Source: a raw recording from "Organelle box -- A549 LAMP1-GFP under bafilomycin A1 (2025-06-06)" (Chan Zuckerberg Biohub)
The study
Live, uninfected A549 human lung adenocarcinoma cells, endogenously GFP-tagged at LAMP1 (a lysosome marker), were given bafilomycin A1 (5 or 50 nM), which blocks lysosomal acidification, or DMSO vehicle. Imaging began about 3 h or 20 h after treatment, with nine fields per condition.

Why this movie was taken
It is one field of well 06, given 50 nM bafilomycin A1 3 h before the first frame. The collection allows comparison of dose, treatment time and vehicle; this field was not chosen for what it shows. Top left: LAMP1-GFP; top right: brightfield, one plane; bottom left: nuclear stain; bottom right: merge, GFP green and nuclei magenta. Only 4 frames, at 3, 4.65, 5.65 and 6.65 h after treatment, so no untreated period is seen and cells can move, divide or detach unseen between frames. Spinning-disk confocal, 0.349 µm per pixel. GFP is a maximum projection that may not span the full cell depth. Fluorescence is reduced in size, shown at fixed contrast with gamma 0.7, and may saturate; bleaching, drift and focus are uncorrected. Fields of one well may overlap and are not independent replicates.

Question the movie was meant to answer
Do the LAMP1-GFP signal, the cells and their nuclei change between about 3 and 7 h after 50 nM bafilomycin A1, and if so, how?

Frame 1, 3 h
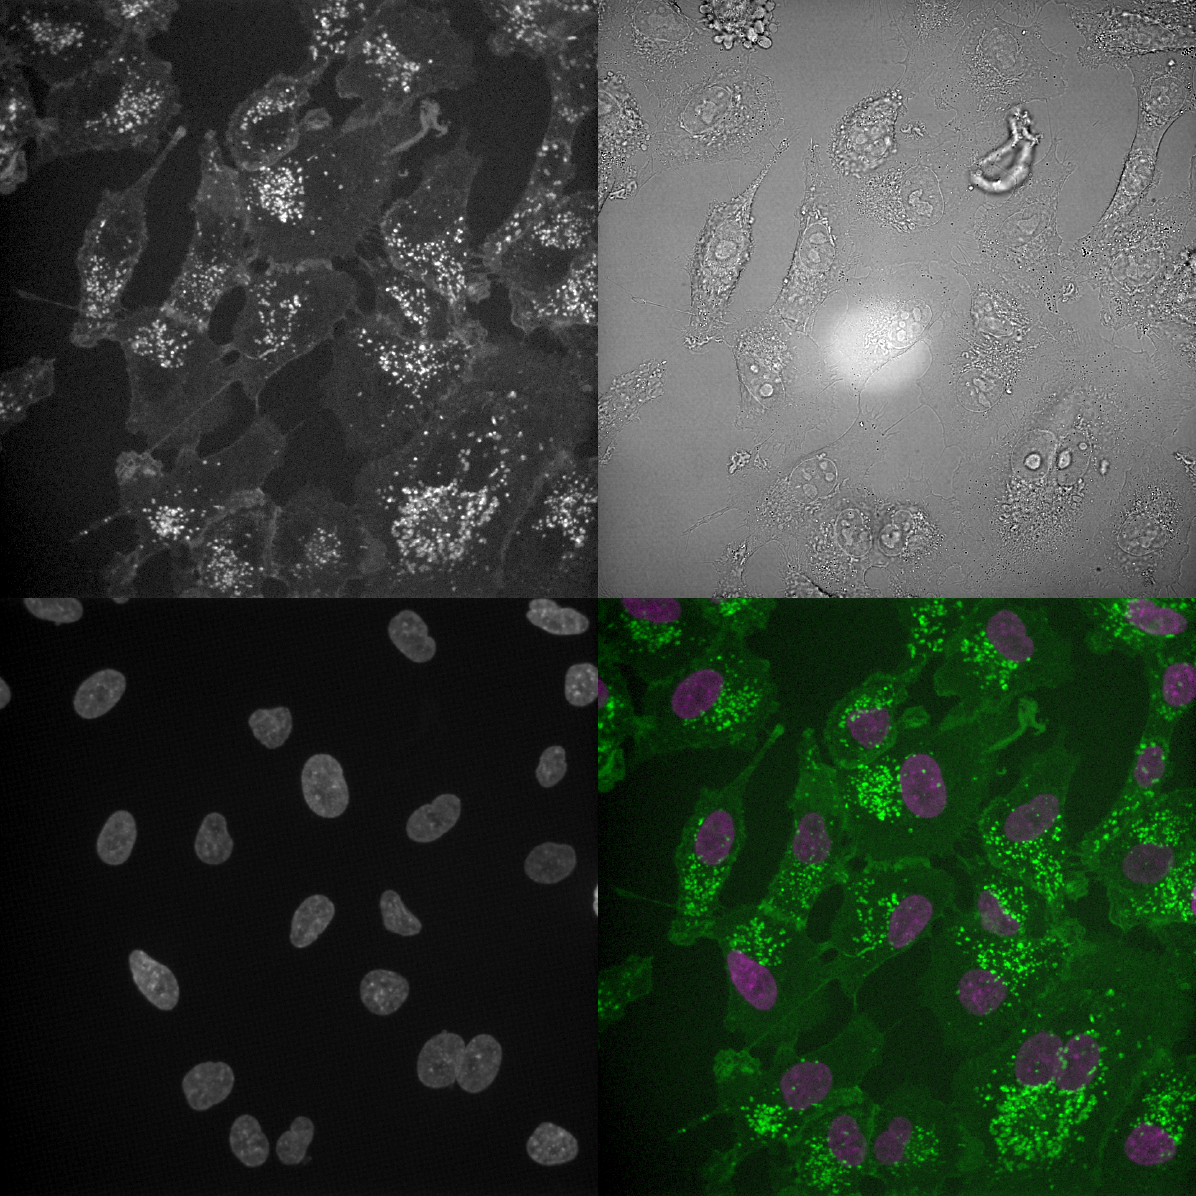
LAMP1 is a heavily glycosylated protein of the late endosome and lysosome membrane, so LAMP1-GFP maps the degradative compartment of these A549 cells. Normally the V-ATPase pumps protons into the lysosome, and the acidic lumen activates hydrolases that digest endocytosed and autophagic cargo. Bafilomycin A1 binds the c-ring in the pump's membrane sector and stops it (PMC7979754). In prostate cancer cells LAMP1 compartments then grow larger and more numerous, but over 24 to 48 h (PMC5703614). The GFP reports where LAMP1 is, not pH. A tag on LAMP1's short cytosolic tail, the usual design, would not itself brighten as the lumen neutralises.

Three hours into treatment, most cells remain spread and attached, and most lysosomes are still separate puncta. Some cells gather them beside the nucleus, where microtubules usually converge, while spindle-shaped cells spread them along their length. Fainter LAMP1 along cell edges and thin protrusions probably marks a plasma-membrane pool. The largest lysosome population lies beside two touching nuclei, either one binucleate cell or two close neighbours. A few cells bleb: one at the upper edge is covered in round blebs, yet LAMP1-positive lysosomes and a flat margin lie beneath them, so this is more likely pressure-driven blebbing of a living cell than death. Vehicle fields contain blebbing cells too. Nuclei show interphase chromatin without mitotic figures or obvious fragmentation; most are smooth, a few already notched or lobed, one with a tiny bud. With no untreated period, none of this can be assigned to the drug.

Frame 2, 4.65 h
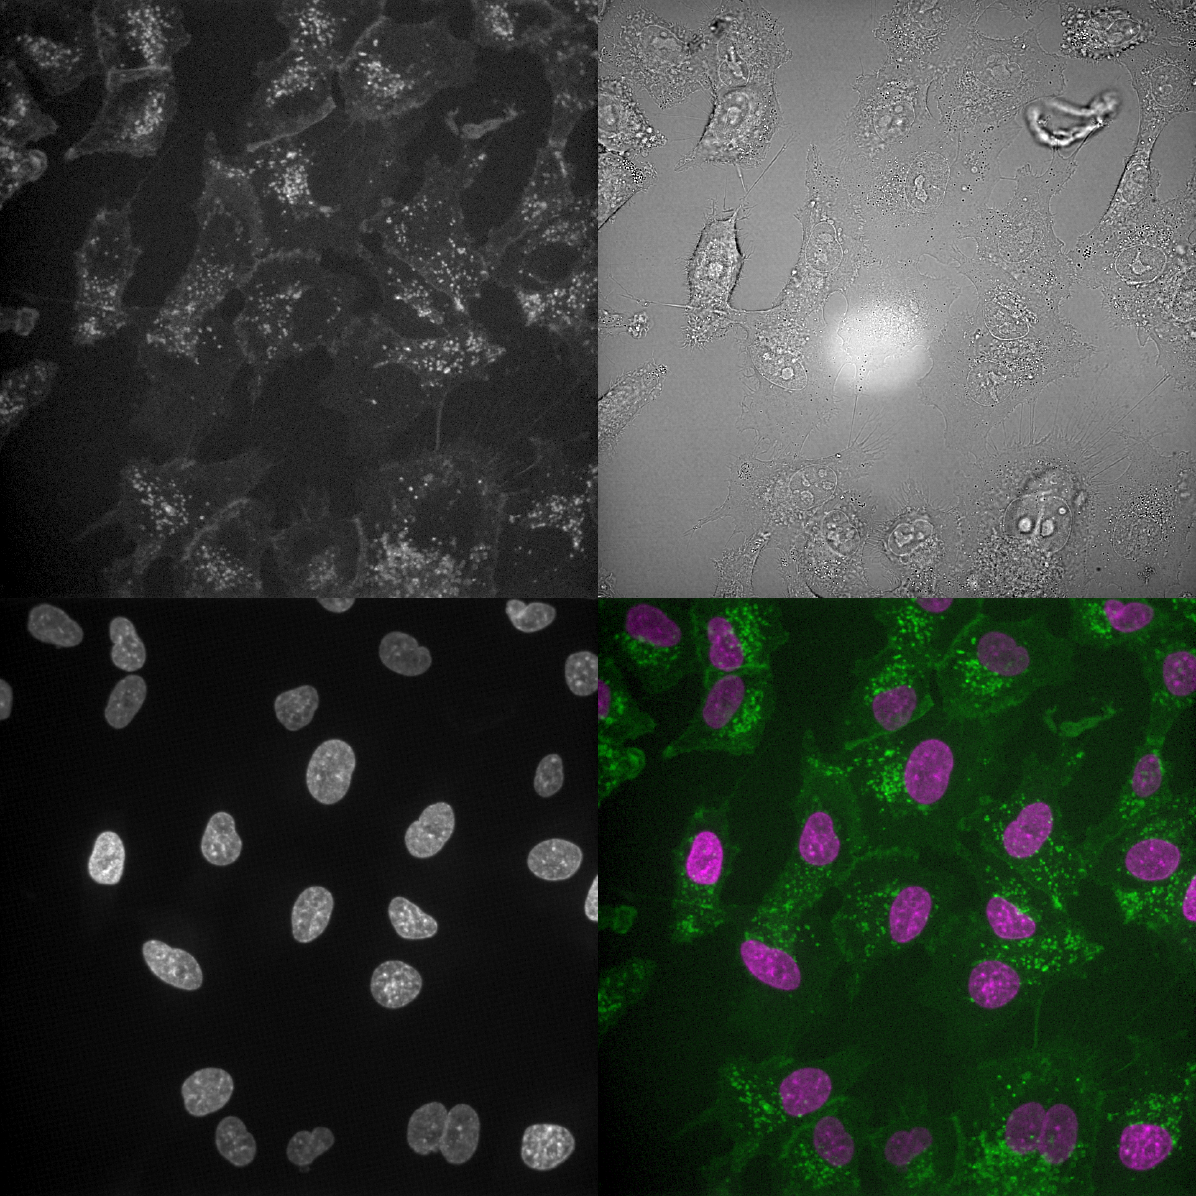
Blebbing cells smooth out and spread. Where the blebbed body stood at the upper edge, a flat cell now lies with an intact nucleus and a full set of lysosomes, pressed against its neighbour along a LAMP1-lined border. It is probably the same cell after its cortex re-attached to the membrane, which would make the earlier blebs reversible; an unseen arrival or division is less likely. Another beaded cell nearby has flattened too.

Lysosomes stay separate puncta, with no clear swelling or shared move toward nucleus or periphery. LAMP1-GFP dims across nearly every cell. Around nuclei in the upper cells it falls to about 87% of its first value, the same as in a 3 h vehicle field, so bleaching or another imaging effect probably accounts for most of this. The middle and lower cells fall further, to about 65%, which is unexplained.

Nuclear stain rises unevenly: it roughly doubles or more in many middle and lower nuclei but barely changes in most upper ones and in the paired nuclei. Faster dye entry would explain this, perhaps through a leakier membrane or weaker efflux. The nuclei keep their size and earlier contours, without fragmentation.

The cells remain motile. The paired nuclei and their lysosome mass shift together, favouring one binucleate cell, though not proving it. A spindle-shaped cell has withdrawn its long protrusion and become compact, with the strongest gain in nuclear stain, about threefold; ordinary tail retraction or early stress could explain this.

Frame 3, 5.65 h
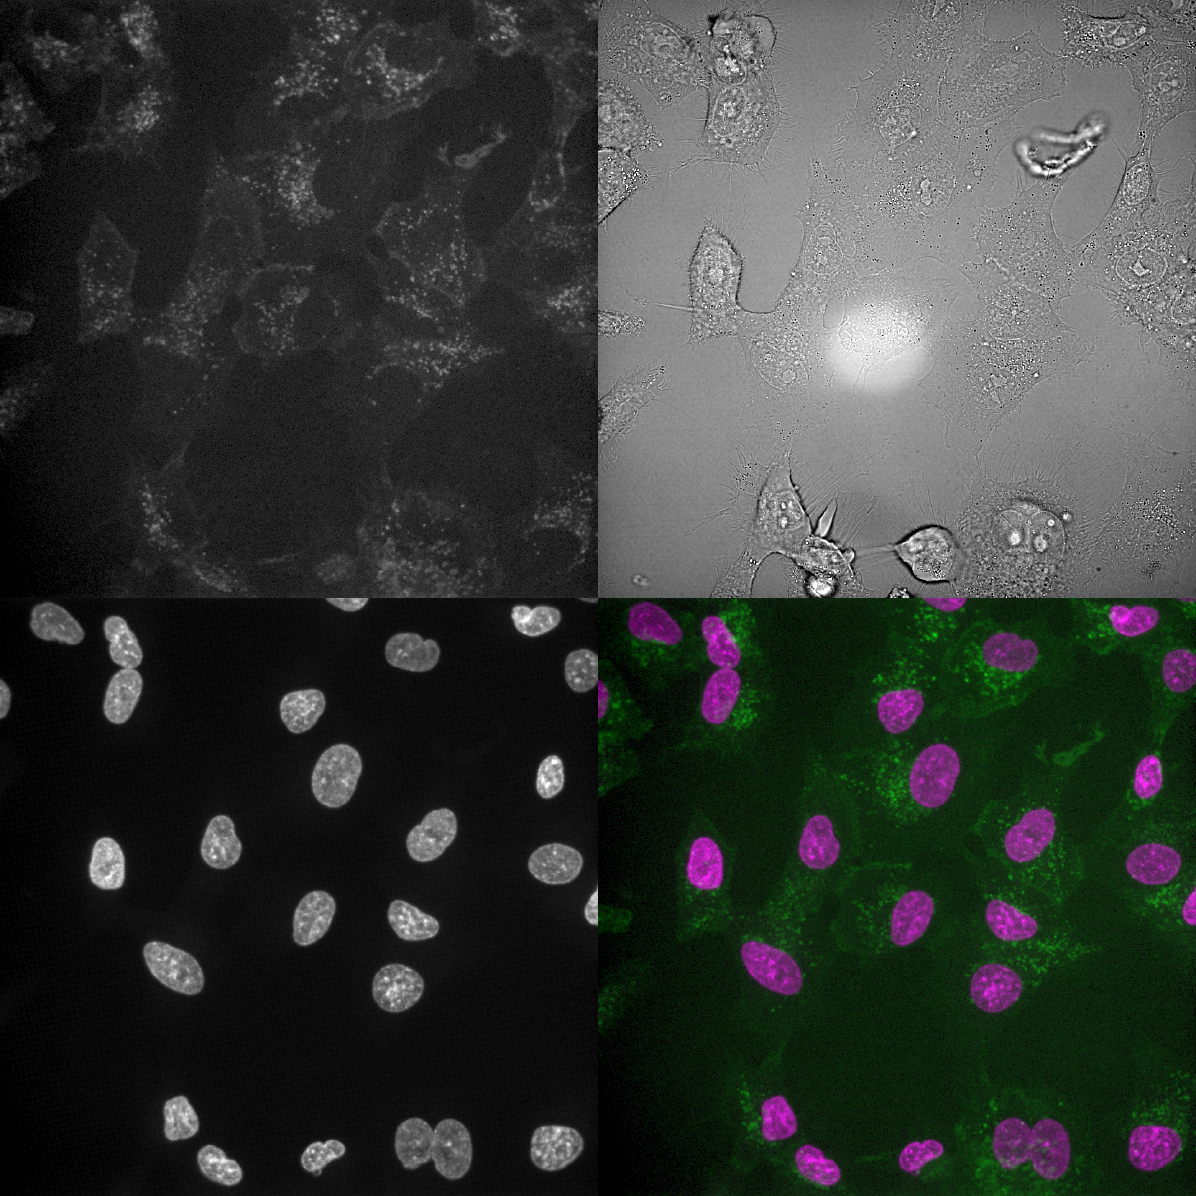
Three neighbouring cells at the lower edge have pulled in their spread margins within the hour. Two are now thick and angular, trailing thin fibres where they had been attached. The third has rounded up, joined to the group by a fine strand. Actomyosin contraction outpacing adhesion probably drives this. Their nuclei lose about a fifth to a quarter of their projected area and crease, as expected when the spreading tension that flattens them is lost. Without condensed chromosomes or fragmented chromatin, neither mitotic rounding nor late apoptosis is supported. Early stress from bafilomycin is possible, but nearby cells stay flat, and a longer-treated vehicle field also gains rounded, blebbing cells at its third time point. At the upper edge, the cell that had flattened from its blebbed state has thickened again and pushed out one large bleb.

The spindle-shaped cell stays compact, with the same length and nuclear size as an hour before; its lost protrusion has not regrown. A narrow cell at the right now has a much brighter nucleus, more than doubled without a matching loss of area, so dye uptake rather than compaction probably explains most of it. Stain also rises in upper nuclei that had changed little before.

LAMP1-GFP dims again across the field. In the flat upper cells it is about two-thirds of its first value, as in a 3 h vehicle field, so bleaching remains the simplest reading. Surviving lysosomes remain puncta without evident swelling. The mass beside the paired nuclei looks less dense as those nuclei splay apart.

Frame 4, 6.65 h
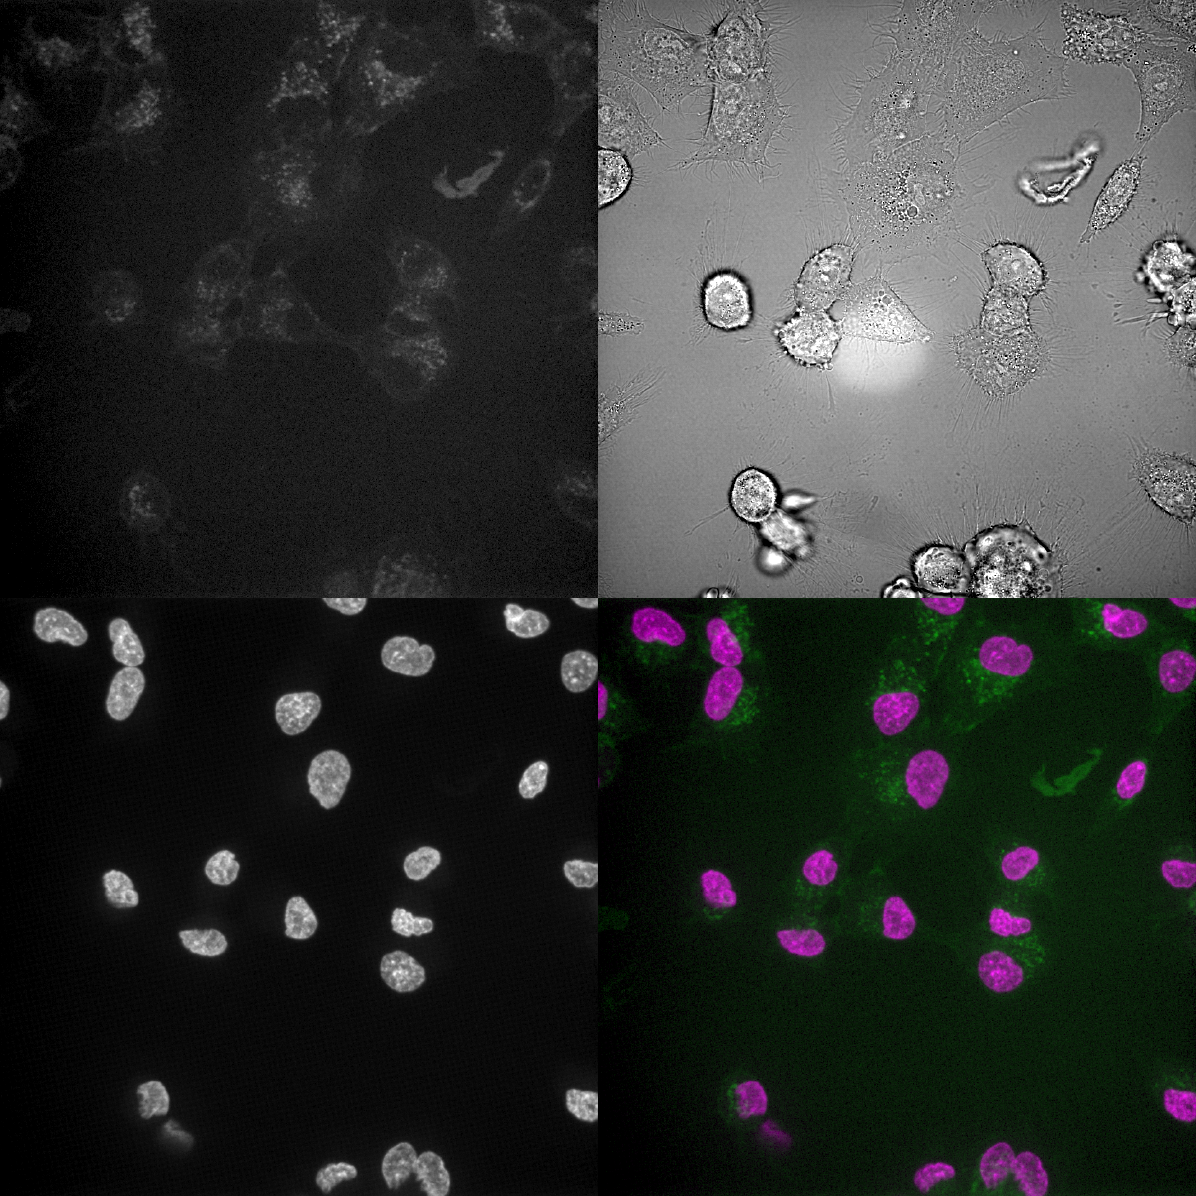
Contraction is no longer confined to the lower group: within an hour, cells across the middle and lower field have pulled in, and several have rounded up, the spindle-shaped cell among them. Straight fibres radiate from their shrunken bodies, the retraction fibres left where adhesions held as actomyosin pulled the cell inward. Cells in the upper part stay flatter, though some have fibre-fringed edges, so the response is uneven. The nuclei that gained most stain by 4.65 h are nearly all among the contracted ones, which suggests those cells were already stressed.

Bafilomycin could contribute, perhaps through impaired endosomal recycling, which V-ATPase inhibitors slow in prostate cancer cells (PMC5703614). Two comparisons argue against a simple drug effect: another field of this well keeps nearly all its cells spread, while a longer-treated vehicle field also ends with several rounded or blebbing cells. A 3 h vehicle field stays mostly flat. Light damage or local culture stress fits this patchiness at least as well.

Nuclei in retracted cells shrink, many to roughly half to three-quarters of their earlier projected area, and become creased or more lobed as spreading tension falls, but none shows clear apoptotic fragmentation or mitotic chromosomes. Most upper nuclei keep their size. One lower nucleus is blurred, probably because its cell has lifted. The paired nuclei move together within one rounding body, further favouring a binucleate cell.

LAMP1-GFP dims again, to about half its first value in upper cells, as in vehicle fields, and to about a third where cells contracted. Remaining puncta crowd around nuclei, probably because the cytoplasm has contracted. Rounded cells may extend beyond the projected depth, so extra lysosome loss there remains unproven.

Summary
Lysosomes in these A549 cells receive cargo from endocytosis and autophagy, and the V-ATPase that acidifies them is bafilomycin's target. LAMP1-GFP marks the lysosomal membrane and a probable surface pool, not pH. At 3 h most cells are spread, with separate puncta clustered beside nuclei or strung along elongated bodies; a few cells bleb. By 4.65 h the blebs have largely smoothed out and the cells have flattened, LAMP1-GFP is dimmer and nuclear stain brighter, most of all in middle and lower cells; one spindle-shaped cell has retracted. At 5.65 h three neighbours at the lower edge have contracted, while most cells stay flat. By 6.65 h cells across the middle and lower field have rounded or pulled in, trailing retraction fibres, while upper cells remain flatter. Actomyosin tension overcoming adhesion probably drives this. Nuclei shrink and crease as their cells contract. No chromosome condensation or clear apoptotic fragmentation is seen, so the cells are detaching or stressed rather than demonstrably dead.

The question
All three change, but little of it can be credited to bafilomycin. LAMP1-GFP falls at each step, yet in flat upper cells it ends at about half its first value, as it does in vehicle fields, so bleaching or another imaging effect explains most of it. The steeper fall in the middle and lower cells begins before most contract and is unexplained; by 6.65 h rounding may add to it. Surviving lysosomes remain puncta without clear swelling or a shared move, apart from crowding in contracted cells. Nuclear stain rises in vehicle fields too, so dye uptake is the likely cause. Contraction is this field's strongest change: tracked nuclei end at a median of about 60% of their starting area, against about 90% in a 3 h vehicle field and in another field of this same well. Rounding also appears in a 20 h vehicle field, so it is neither uniform under the drug nor unique to it. With one field per comparison, a bafilomycin contribution is neither shown nor excluded.

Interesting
First, stain uptake foreshadows contraction. All nine tracked nuclei whose stain rose by at least 1.6-fold by 4.65 h later lost about a quarter or more of their area; of six that rose less, three did. A vehicle field shows the same tendency, so faster entry may mark a leakier or stressed membrane independently of the drug. Position is a confounder, since those nuclei lie mainly in the middle and lower field; a viability dye with low-light and stain-free controls would test it.

Second, blebbing at 3 h does not predict death. The blebbed cell at the upper edge appears to flatten by 4.65 h, then contracts and throws out a bleb at 5.65 h. Vehicle cells also bleb at first and smooth out, suggesting a shared disturbance before imaging, such as handling or temperature. This is a guess; imaging every few minutes, with a delay before the first frame, would test it.

Third, the paired nuclei stay together and share one rounding body, with the field's largest lysosome population beside them at 3 h. This is probably a binucleate cell whose lysosome content scales with its size or genome content. Binucleation is fairly likely, scaling a guess; a membrane marker, DNA measurement and lysosome counts per cell volume would test both.

